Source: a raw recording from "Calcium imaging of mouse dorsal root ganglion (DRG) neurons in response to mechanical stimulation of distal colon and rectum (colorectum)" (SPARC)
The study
Mouse colorectum, spinal nerves and DRGs (T12 to S1) are kept alive together ex vivo. The colorectum is distended, sheared by fluid flow (20-30 ml/min) and exposed to chemicals while neurons are imaged, to characterise colorectal afferents and map their locations in the ganglia.

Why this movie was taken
It is one of many recordings made to find which neurons respond to each stimulus. It shows the S1 DRG of a 20-week male (zymosan group; treatment not described). VGLUT2 sensory neurons express GCaMP6f, brighter when calcium rises. The stimulus, read from the file name, is mucosal shear; onset is not recorded. "Lyr1" probably means a focal layer (unsure). Only a small share of the neurons serve the colon. Top: widefield fluorescence, reduced in size. Bottom: same field, aligned, showing local rise over baseline relative to surroundings (black none, white 4%), lightly smoothed; it hides field-wide changes, and movement, focus shifts or debris can light it up. Rings or crescents appearing with tissue shifts are probably dust. 175 frames, one kept in 12, over about 35 s (timed from this mouse's other recordings); brief events can be missed. Scale unknown. Not selected for content; may be uneventful.

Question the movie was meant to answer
Do any neurons in this ganglion change calcium during the recording with mucosal shear, and if so where and when?

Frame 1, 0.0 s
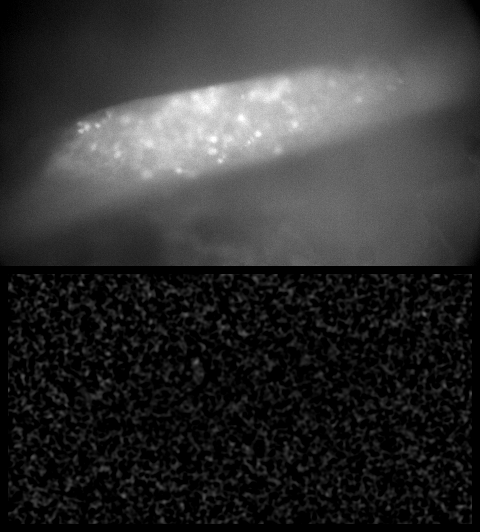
The S1 dorsal root ganglion is a spindle of sensory cell bodies tapering into nerve at its ends. Each neuron sends one axon branch to the periphery and another toward the spinal cord. A few of these neurons innervate the colorectum through the sacral nerve pathway. Fluid moving over the mucosa should deform their endings, open mechanically gated channels and set off action potentials. Spikes that invade the soma open voltage-gated calcium channels, and GCaMP6f brightens within a fraction of a second and fades more slowly, so a shear-sensitive afferent should appear as one soma lighting up.

At this moment the ganglion looks close to rest. Many VGLUT2 neurons glow as separate round somata or merge into a hazy mass, because widefield light also collects cells above and below focus. That steady glow reflects GCaMP expression, resting calcium, depth and probably some autofluorescence in the small sharp specks, so a bright cell is not necessarily an active one. The change map is almost all noise, except for a faint, slightly elongated patch in the crowded cluster near the ganglion's upper edge. It could be one or two neurons with calcium slightly above baseline, perhaps spontaneously, or a small tissue shift; a single frame cannot separate these, nor show whether shear has begun.

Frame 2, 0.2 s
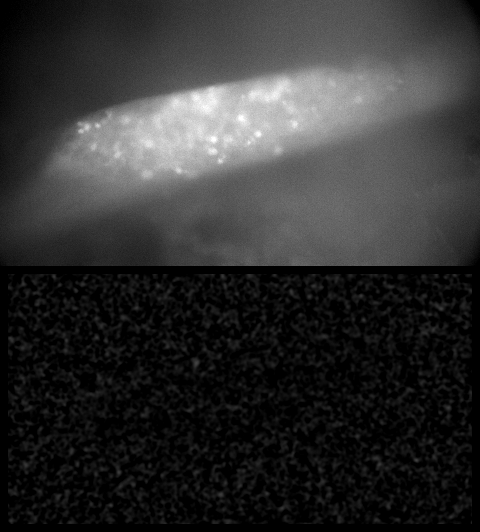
The ganglion stays near rest, and no neuron begins a calcium rise in this interval. The faint patch in the crowded cluster near the upper edge dims by about a quarter within 0.2 s and shrinks to a weak spot at its upper end. The speckle outside the ganglion weakens by about the same fraction, so most of that dimming is not neuronal, and the spot itself is still there. If it is calcium, a neuron may have fired just before recording began, with pumps and buffers now clearing the calcium as GCaMP6f releases it. A slight tissue or focus shift is at least as likely, since an edge of bright cells that sits a little out of register would also leave a weak, lasting spot.

The other somata keep their steady glow. Nothing yet resembles an afferent driven by shear, though flow may not have started, and two frames cannot exclude weak or brief firing.

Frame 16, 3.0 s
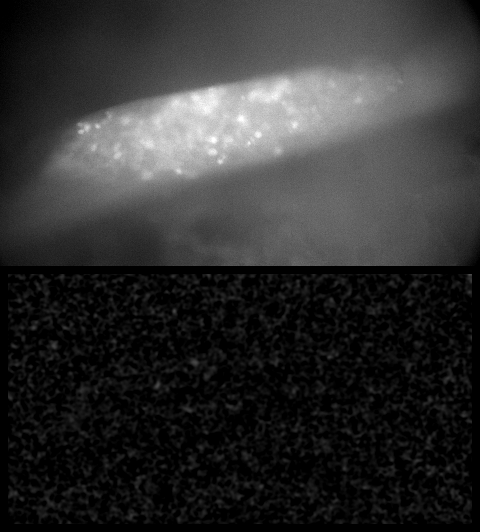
The ganglion stays quiet for these three seconds, and no neuron shows the clear rise and slower fall expected when a burst of spikes lets calcium into the soma. The weak spot in the crowded cluster near the upper edge stays in the same place, barely above the noise and without a clear trend. That argues against the tail of a single earlier burst, which should keep declining as calcium is pumped out. One neuron may be holding its calcium slightly high through sparse ongoing firing, but a small, lasting mismatch in position or focus would look the same.

A faint band comes and goes along the upper margin at about 1.2 to 2 s, and a thin crescent appears deeper in the ganglion. Both probably reflect slight tissue movement, since they follow edges rather than filling round somata. If shear has started, it has not yet visibly recruited an afferent here.

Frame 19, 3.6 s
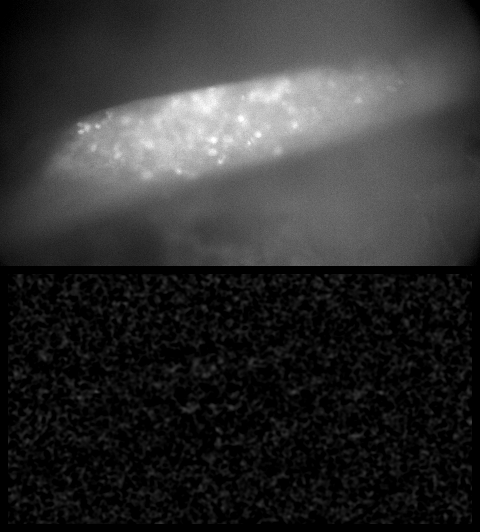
The ganglion remains quiet, and no soma starts a calcium rise over these 0.6 s. The weak spot in the crowded cluster near the upper edge holds until 3.2 s, then dims by about a quarter and breaks up by 3.6 s into a few faint patches close to the level of the surrounding flicker. A second weak spot, slightly deeper in the ganglion, fades over the same time.

Two neighbouring neurons could both be ending sparse firing, but a faint spot outside the ganglion also weakens and drifts, and the ganglion itself jumps slightly in position over these frames. A small shared shift in tissue or focus therefore explains all three more simply, and it weakens my earlier suggestion that one neuron was holding its calcium high. The thin crescent deeper in the ganglion persists without growing or filling a round cell body, so it still looks like an edge effect. If shear is already deforming the mucosa, any colorectal afferents in view are not firing enough to lift somatic calcium detectably.

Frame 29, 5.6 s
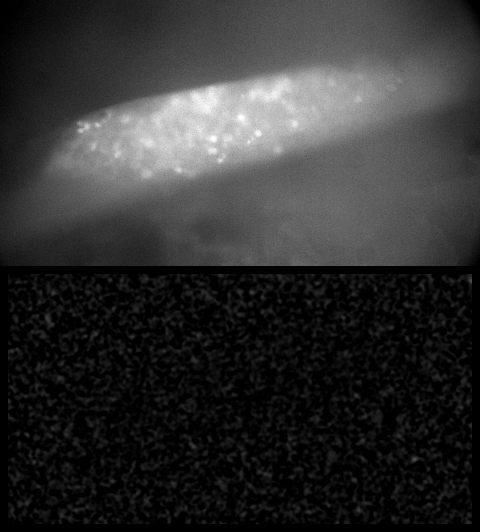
The ganglion's neurons stay at rest for these two seconds, with no soma making a clear calcium rise. The weak patches in the crowded cluster near the upper edge linger until about 5.4 s. They then sink toward the noise by 5.6 s, together with a pair of thin crescents deeper in the ganglion. Separate neurons would clear calcium at their own rates, so a joint disappearance within about 0.4 s points to a shared cause. By 5.6 s the whole ganglion also sits slightly higher than at 3.6 s, so tissue movement probably explains these signals, and the case for a tonically firing neuron is now weak.

Bath flow or a tug through the attached nerve could shift the ganglion this way, but neither dates the onset of shear. Any afferents already being sheared are firing too little, or too deep in the tissue, to detect.

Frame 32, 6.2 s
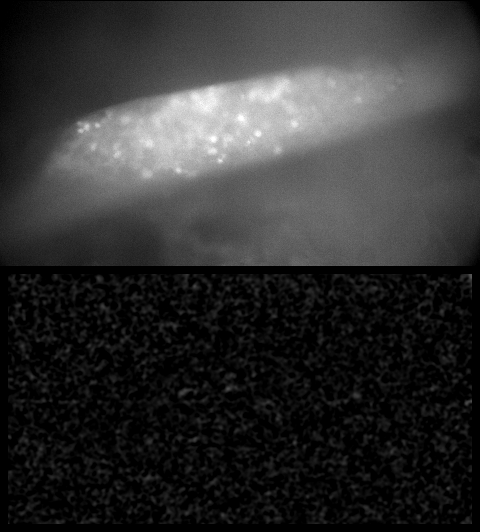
One neuron near the ganglion's lower margin, toward one tapering end, has probably fired briefly. A compact, filled spot is clear there by 5.8 s, peaks at about 6.0 s with the spot some 2.5% brighter relative to its surroundings, and is already fading at 6.2 s, without moving. A few spikes would give a rise and fall this short, because in similar preparations GCaMP6f signals in these somata usually return to baseline within 1 to 2 s (PMC6513768). No distinct soma lies beneath it, so the cell would have to be dim or out of focus. Small cells toward the other end soften very slightly and the tissue has just shifted, so movement could contribute, but other places along the same margin do not light up.

The thin arcs lost at 5.6 s are replaced by 5.8 s by arcs that curve the other way, on the opposite side of the same dark centre. They fill no soma, so they look like two rims of one object slipping in and out of register rather than neurons firing. A single brief event, with flow onset unknown, cannot be assigned to shear.

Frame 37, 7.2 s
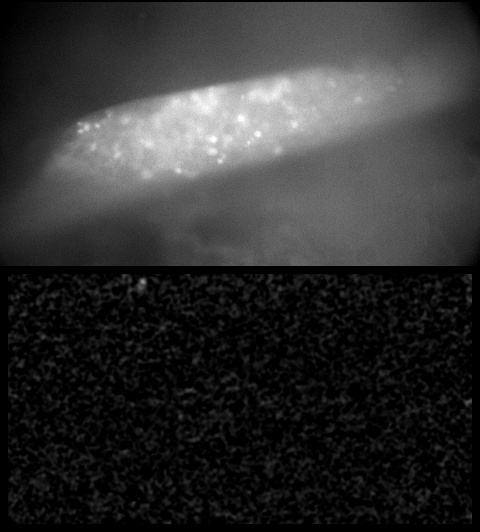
The ganglion's neurons stay at rest through this second, and no soma makes a calcium rise. The strongest new signal lies well outside the ganglion, where no sensory cell bodies are visible. It enters at the edge of the field at 7.0 s and has moved inward by 7.2 s, with a very faint speck at the same place in the fluorescence. A responding soma would brighten in place, so this is probably a particle drifting in the bath. It suggests that fluid is moving around the ganglion, but not that flow has begun over the colonic mucosa.

Within the ganglion, the crescent weakens by 6.6 to 6.8 s and is faintly back at 7.0 to 7.2 s, still thin and without filling a cell body. This repeat supports small tissue movements rather than firing. Any shear-sensitive afferents in view remain silent or below detection.

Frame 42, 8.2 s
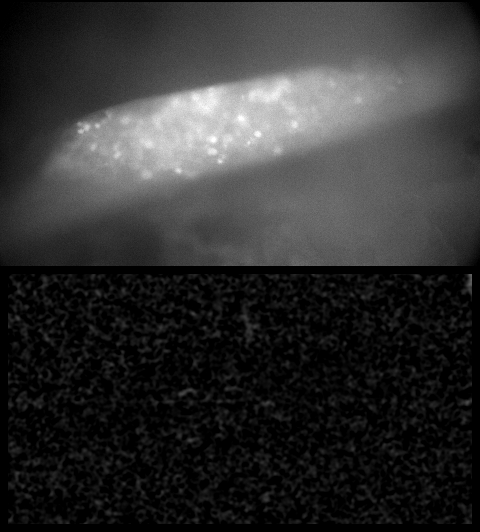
The ganglion's neurons stay at rest through this second, and no soma makes a calcium rise. The thin crescent deep in the ganglion dims a little at 7.6 s and is clearer again at 8.0 to 8.2 s. A neuron firing again would brighten across its whole round body, but this signal stays a narrow arc, with only faint traces nearby. I earlier favoured the rim of an object slipping in and out of register; dust in the light path, exposed as the tissue shifts and is realigned, would be such an object and now seems the likeliest one.

The drifting speck outside the ganglion fades by 7.4 s and is gone by 7.6 s, as expected if a bath particle left focus. At 8.0 to 8.2 s a faint streak lies just beyond the ganglion's upper margin, where no cell bodies are visible, so it is probably another particle or a movement effect. If shear has begun, it is driving no detectable response in any afferent in view over this second.

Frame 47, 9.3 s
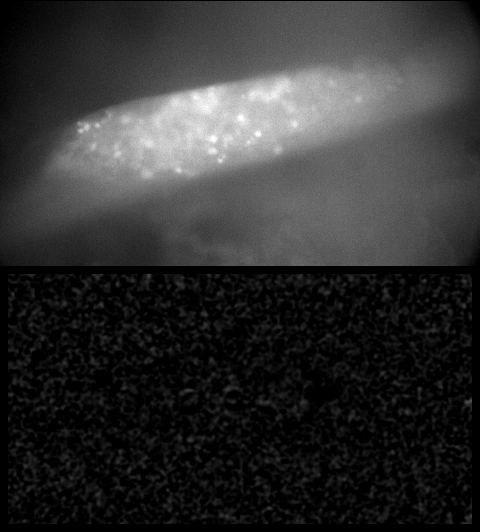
The ganglion's neurons stay at rest through this second, and no soma makes a calcium rise. The streak beyond the upper margin, which I could only call a particle or movement effect, now looks more like drifting material. It reaches the margin by 8.4 to 8.6 s, then a patch of reduced signal moves steadily across the ganglion toward its lower margin by 9.3 s. Calcium changes stay within individual neurons, so this travelling shadow is probably debris in the bath blocking some light. A weak response beneath it could be briefly masked.

The crescent persists, and its weaker neighbour also becomes curved by 8.9 to 9.3 s, so both look like partial rings of similar form. Two neurons firing should brighten across their cell bodies, so the pair strengthens the case for dust in the light path, exposed as the ganglion shifts slightly. Mucosal shear, if it has begun, produces no detectable afferent response in this second.

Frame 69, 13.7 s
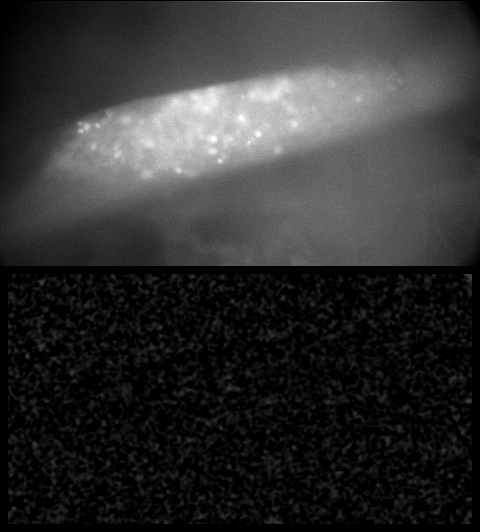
The ganglion's neurons stay at rest over these 4.4 s, and no soma makes a clear calcium rise. The travelling shadow has gone by 10.1 s and leaves no bright cell behind. A strong burst hidden beneath it would probably have left a slowly clearing calcium tail, so little seems to have been missed there.

The crescent closes into a nearly complete ring at 10.1 s and opens into an arc again by 10.7 s. Its neighbour varies too, and by 13.7 s both are faint or lost. A firing neuron would fill with signal instead of leaving a dark centre, so this further supports dust exposed by small tissue shifts.

At 13.7 s a very faint, rounder patch lies near a dim soma toward one tapering end. It barely exceeds the flicker and appears in one frame only, so it does not yet count as a response. If shear is under way, no afferent in view is detectably recruited.

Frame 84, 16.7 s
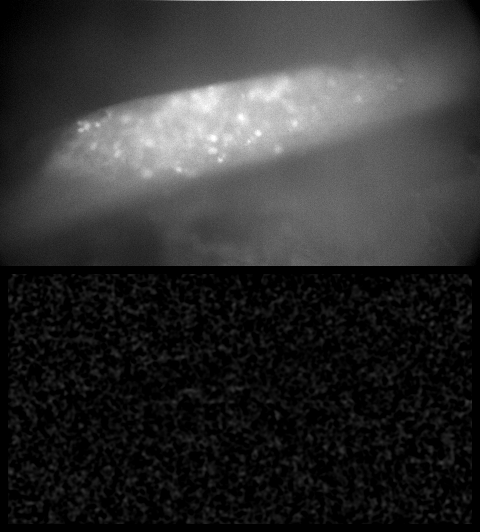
The ganglion's neurons stay at rest over these three seconds, and no soma makes a calcium rise. The very faint patch near a dim soma at 13.7 s is gone by 14.1 s and does not return, so it was probably flicker. Firing strong enough to load a soma with calcium would normally leave a decaying tail across several of these frames.

The two thin arcs deep in the ganglion are faintly back from 14.1 s, vary in strength, and are still weakly present at 16.7 s, when the somata also sit slightly higher. They still fill no cell body, in keeping with dust exposed by small tissue shifts.

In other mouse studies, some pelvic nerve afferents respond to light stroking of the mucosa, and many of their somata lie in L6 and S1 ganglia. Silence nearly halfway through could therefore mean that shear has not started, that it is too gentle, or that responsive cells are absent from view or too deep. This recording cannot yet separate these.

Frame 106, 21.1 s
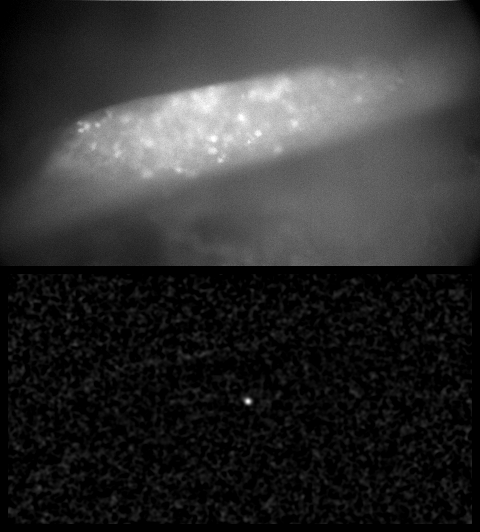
One small neuron in the middle of the ganglion has begun firing, the strongest calcium rise so far. It is lost in the noise at 17.5 s, faint at 17.9 s, clear by 18.3 to 18.9 s and strong from 19.5 to 21.1 s, when it is about 5 to 6% brighter relative to its surroundings. The signal is a compact filled spot that stays in place. No distinct soma is visible there at rest, and the bright cell and the small speck beside it do not change, so the firing cell is probably dim or just out of focus. Dust gave arcs and bath particles drifted; a tissue or focus shift should have affected those neighbours too.

Calcium building over about a second and a half and then staying high points to repeated spikes. GCaMP6f signals in these somata usually return to baseline within 1 to 2 s (PMC6513768), so one brief burst should not hold it up this long. The signal dips slightly at about 20.7 s and recovers by 21.1 s, as if firing came in waves.

At 20.5 to 21.1 s a much weaker patch appears near the lower margin, where a spot flashed at about 6 s; the same dim cell may have fired a few spikes. Slowly adapting firing to shear could produce the stronger response, but so could spontaneous activity, because flow onset is unknown. Faint bands along the upper margin still look like tissue movement.

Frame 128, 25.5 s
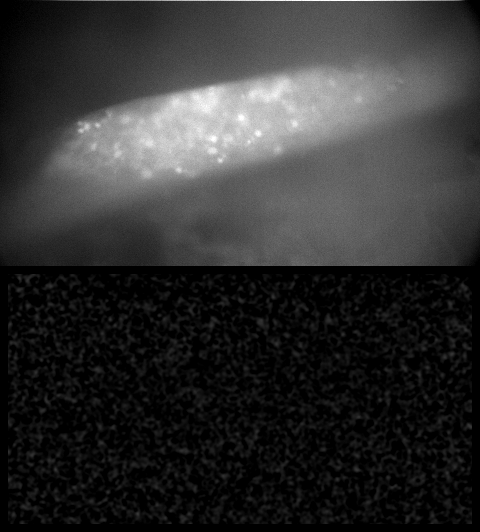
The small neuron in the middle of the ganglion is winding down and then stops firing. Its calcium signal is still near its peak at 21.7 s, declines gradually to about half by 23.7 s, drops quickly through 24.0 to 24.3 s, and after a last weak shoulder near 24.8 s is lost in the noise by 25.5 s. The rise took about a second and a half and the fall about three seconds. That asymmetry, at one fixed spot, strengthens the case for real somatic calcium.

The last drop takes only about half a second, so this soma can clear calcium quickly, and in similar preparations the GCaMP6f signal usually recovers within 1 to 2 s (PMC6513768). The slower decline before it therefore probably reflects firing that tapers off rather than sluggish pumps or mitochondria. The signal stayed above half its peak for more than five seconds, which favours sustained spiking over one burst. The brighter neighbour did not take part.

A weak, filled patch near the lower margin, toward one tapering end, lights at 23.5 to 24.3 s and fades by 24.7 s. It lies where brief spots appeared at about 6 and 20.7 s, so a second, dim neuron is probably firing a few spikes at a time. An adapting afferent, a brief stimulus and spontaneous firing all remain possible.

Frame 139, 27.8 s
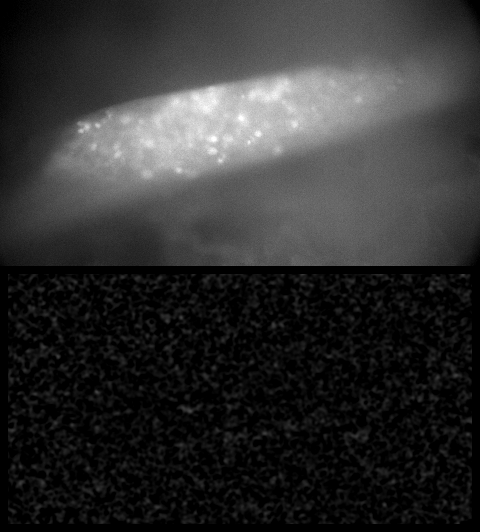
A dim neuron near the lower margin, toward one tapering end, has probably fired again, while the small neuron that fired in mid-ganglion does not fire over these 2.3 s. A filled spot appears near the margin at 26.6 s, peaks at 26.8 s about 2% above its surroundings, and is lost by 27.2 to 27.4 s. It is the brightest point in the ganglion at that moment and sits where weaker spots appeared at about 6, 20.7 and 23.8 s. Dust or a shifting edge could recur at one place, but this signal fills a round patch and the rest of the margin does not follow it. No clear soma lies beneath it, so the cell remains dim or out of focus. Its brevity fits a very few spikes.

The mid-ganglion neuron's signal stays close to the noise, so any remaining spikes are too sparse to lift somatic calcium detectably. If shear is still running, this cell is not a steadily firing shear sensor. It could have adapted, responded only to a change in flow, or fired spontaneously; in other work colonic mucosal afferents are mostly silent at rest and answer light stroking with a brief burst (PMC6288476). A faint, elongated mark deep in the ganglion appears at 27.8 s and fills no cell body.

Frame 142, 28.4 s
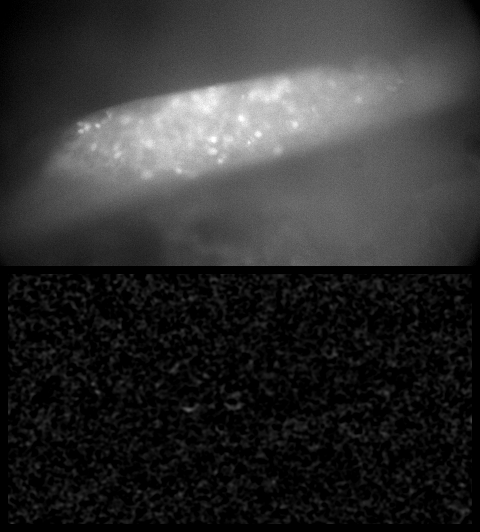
The ganglion's neurons stay at rest over these 0.6 s, and the small mid-ganglion neuron stays silent, now about three seconds after its signal was lost in the noise. The dim cell near the lower margin is also quiet. The faint, elongated mark I noted at 27.8 s was the first sign of the familiar arcs changing: it sharpens into a thin crescent by 28.0 s, and its neighbour follows, curving by 28.2 to 28.4 s. Both now lie on the lower rims of their dark centres, as they did before 5.6 s, instead of the upper rims seen since. Neither fills a cell body. Two neurons would be unlikely to redraw the same pair of partial rings each time they fired, so dust exposed by a small tissue shift remains the best reading, and the flip of rims fits the tissue having moved back.

A tiny speck away from the arcs stays near the level of the flicker, too weak to count as firing. The long transient in mid-ganglion therefore remains the one strong neuronal event, still without a known link to shear.

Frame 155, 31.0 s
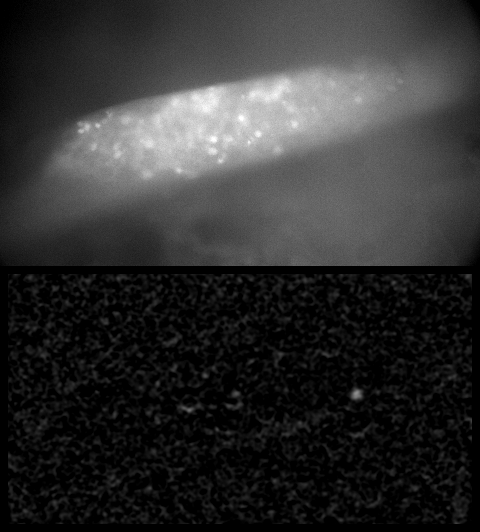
The dim neuron near the ganglion's lower margin, toward one tapering end, has started to fire again, more strongly than before. A faint, diffuse patch at 30.4 to 30.8 s becomes a compact, filled spot by 31.0 s, about 4% brighter relative to its surroundings, as a soma would if spikes were letting calcium in. It lies at the same place as the brief spots at about 6, 23.8 and 26.8 s. I see no clear soma beneath it, so the cell would have to be dim or out of focus. A faint band along that margin shows that the tissue edge is also shifting slightly, but a particle drifting in by chance would hardly return to this exact place. Real somatic calcium should stay put and fade over a second or so, so the next frames will be a further test.

The paired arcs persist without filling a cell body. A similar arc, clear by 29.8 s, lies outside the ganglion, where no somata are visible, which strengthens the case for dust. The mid-ganglion neuron shows no second rise. The two neurons have fired at largely different times, which gives no sign of a shared shear onset.

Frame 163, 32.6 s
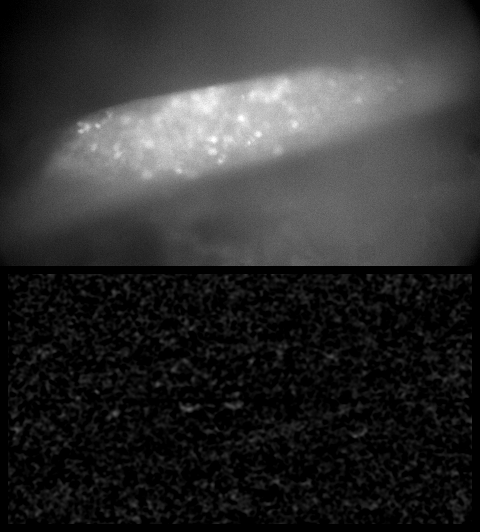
The neuron near the ganglion's lower margin has finished a short burst. Its signal peaks at about 31.2 s, dims by 31.6 s, is faint at 31.8 to 32.0 s and is lost by 32.4 to 32.6 s, always as a filled spot in one place. That passes the test I set at 31.0 s. A rise within about 0.6 s, then a fall by half in about half a second, fits a few closely spaced spikes followed by calcium clearance and GCaMP6f unbinding. The mid-ganglion neuron stayed high for more than five seconds, so this cell probably fired a much shorter train.

No clear soma lies beneath the spot, which is broader than the mid-ganglion one, as a larger or more defocused cell would be. A strip of reduced signal beside it at 31.6 to 32.6 s also suggests passing material or tissue movement, which could have contributed.

The arcs outlast the transient unchanged in form, and no other soma joins. Brief, separate events in two cells look more like independent firing than shared recruitment by shear, though staggered thresholds cannot be excluded.

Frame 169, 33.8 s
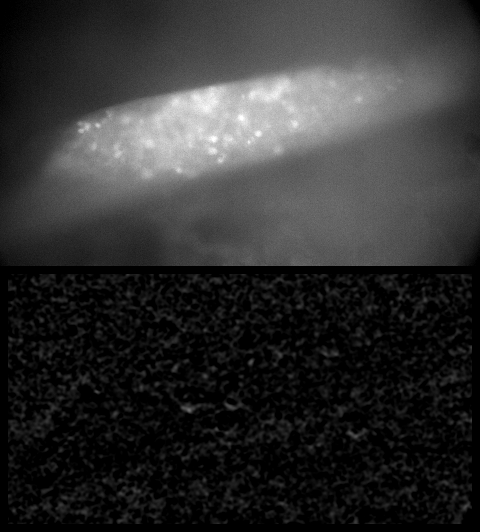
The ganglion's neurons are at rest over these 1.2 s. Neither of the two neurons that have fired shows a new clear rise, so neither is firing steadily enough to keep somatic calcium detectably raised. For the lower-margin cell, silence between bursts is what the earlier, well separated spots would lead one to expect.

A weak spot among the small cells toward one tapering end is faintly present at 32.6 to 32.8 s and sinks toward the flicker by 33.8 s. One of those cells could be clearing the last calcium from a little firing, but the spot is barely above the noise and its start is not seen here. The tissue edge is still shifting slightly, so I do not count it as a third responder.

The paired arcs and the similar arc outside the ganglion persist, and one of the pair curves further around a dark centre at 33.8 s, as expected of dust rather than a filling soma. With the recording almost over, there is still no shared recruitment that would mark the onset of shear.

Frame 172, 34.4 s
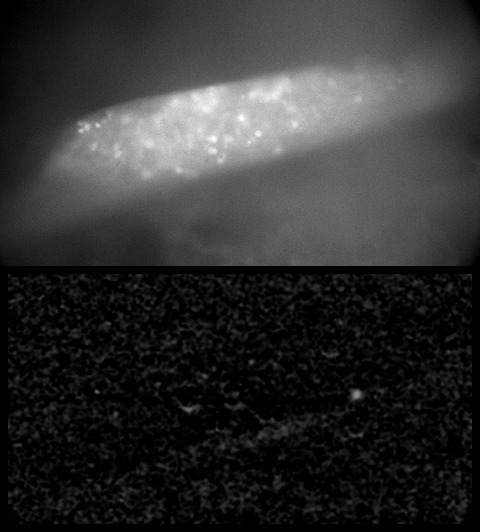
The neuron near the ganglion's lower margin, toward one tapering end, is firing another burst just as the recording ends. Its signal is at the noise at 33.8 s, clear at 34.0 s and stronger at 34.2 s, then holds near that level at 34.4 s as a compact, filled spot that stays in place. A rise within about 0.4 s fits spikes opening somatic calcium channels and GCaMP6f binding the calcium that enters.

The spot coincides with the one at 31.2 s and reaches nearly the same brightness, about 4.5% above its surroundings, so it is almost certainly the same source about three seconds later. No distinct soma is visible beneath it, so the cell is probably dim or out of focus. A faint band along the same margin shows that the tissue edge is shifting, but that should give a streak rather than a round spot, and a stray particle would not return to the same place. The decay is not yet seen.

Elsewhere the somata stay at rest, so there is still no shared recruitment to link the firing to shear.

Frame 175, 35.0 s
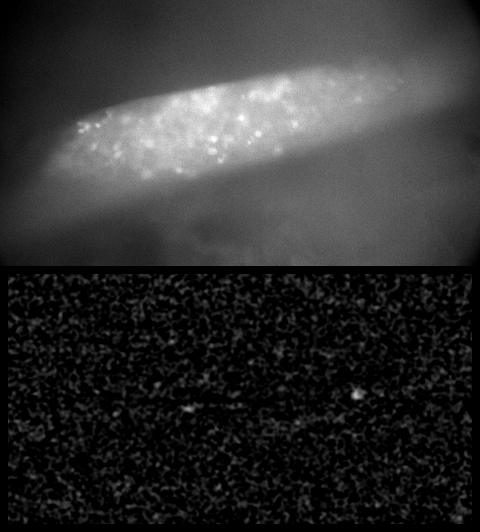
The neuron near the ganglion's lower margin still holds raised calcium as the recording ends, and probably fires again before the first burst has cleared. Its signal remains a filled spot in the same place, dims at 34.6 to 34.8 s, then brightens at 35.0 s. The flicker strengthens everywhere in that last frame, but the spot's own brightness relative to its surroundings also climbs, from about 2.5 to 3% to more than 4%, well beyond its usual scatter. The edge band fades from 34.6 s while the spot recovers, which separates it from tissue movement. One of the dust arcs also looks brighter in the final frame, so some of the increase may not be calcium. With no distinct soma and no final decay seen, the cell remains probable rather than certain.

Overall, one neuron in mid-ganglion fired for about six seconds at 18 to 24 s. A second, dim cell near the lower margin probably fired brief bursts at about 6, 23.8, 26.8, 31 and from 34 s, perhaps also at 20.7 s, with the strongest at the end. These events could be sparse responses to shear or spontaneous firing; without the flow onset, this recording cannot tell which.

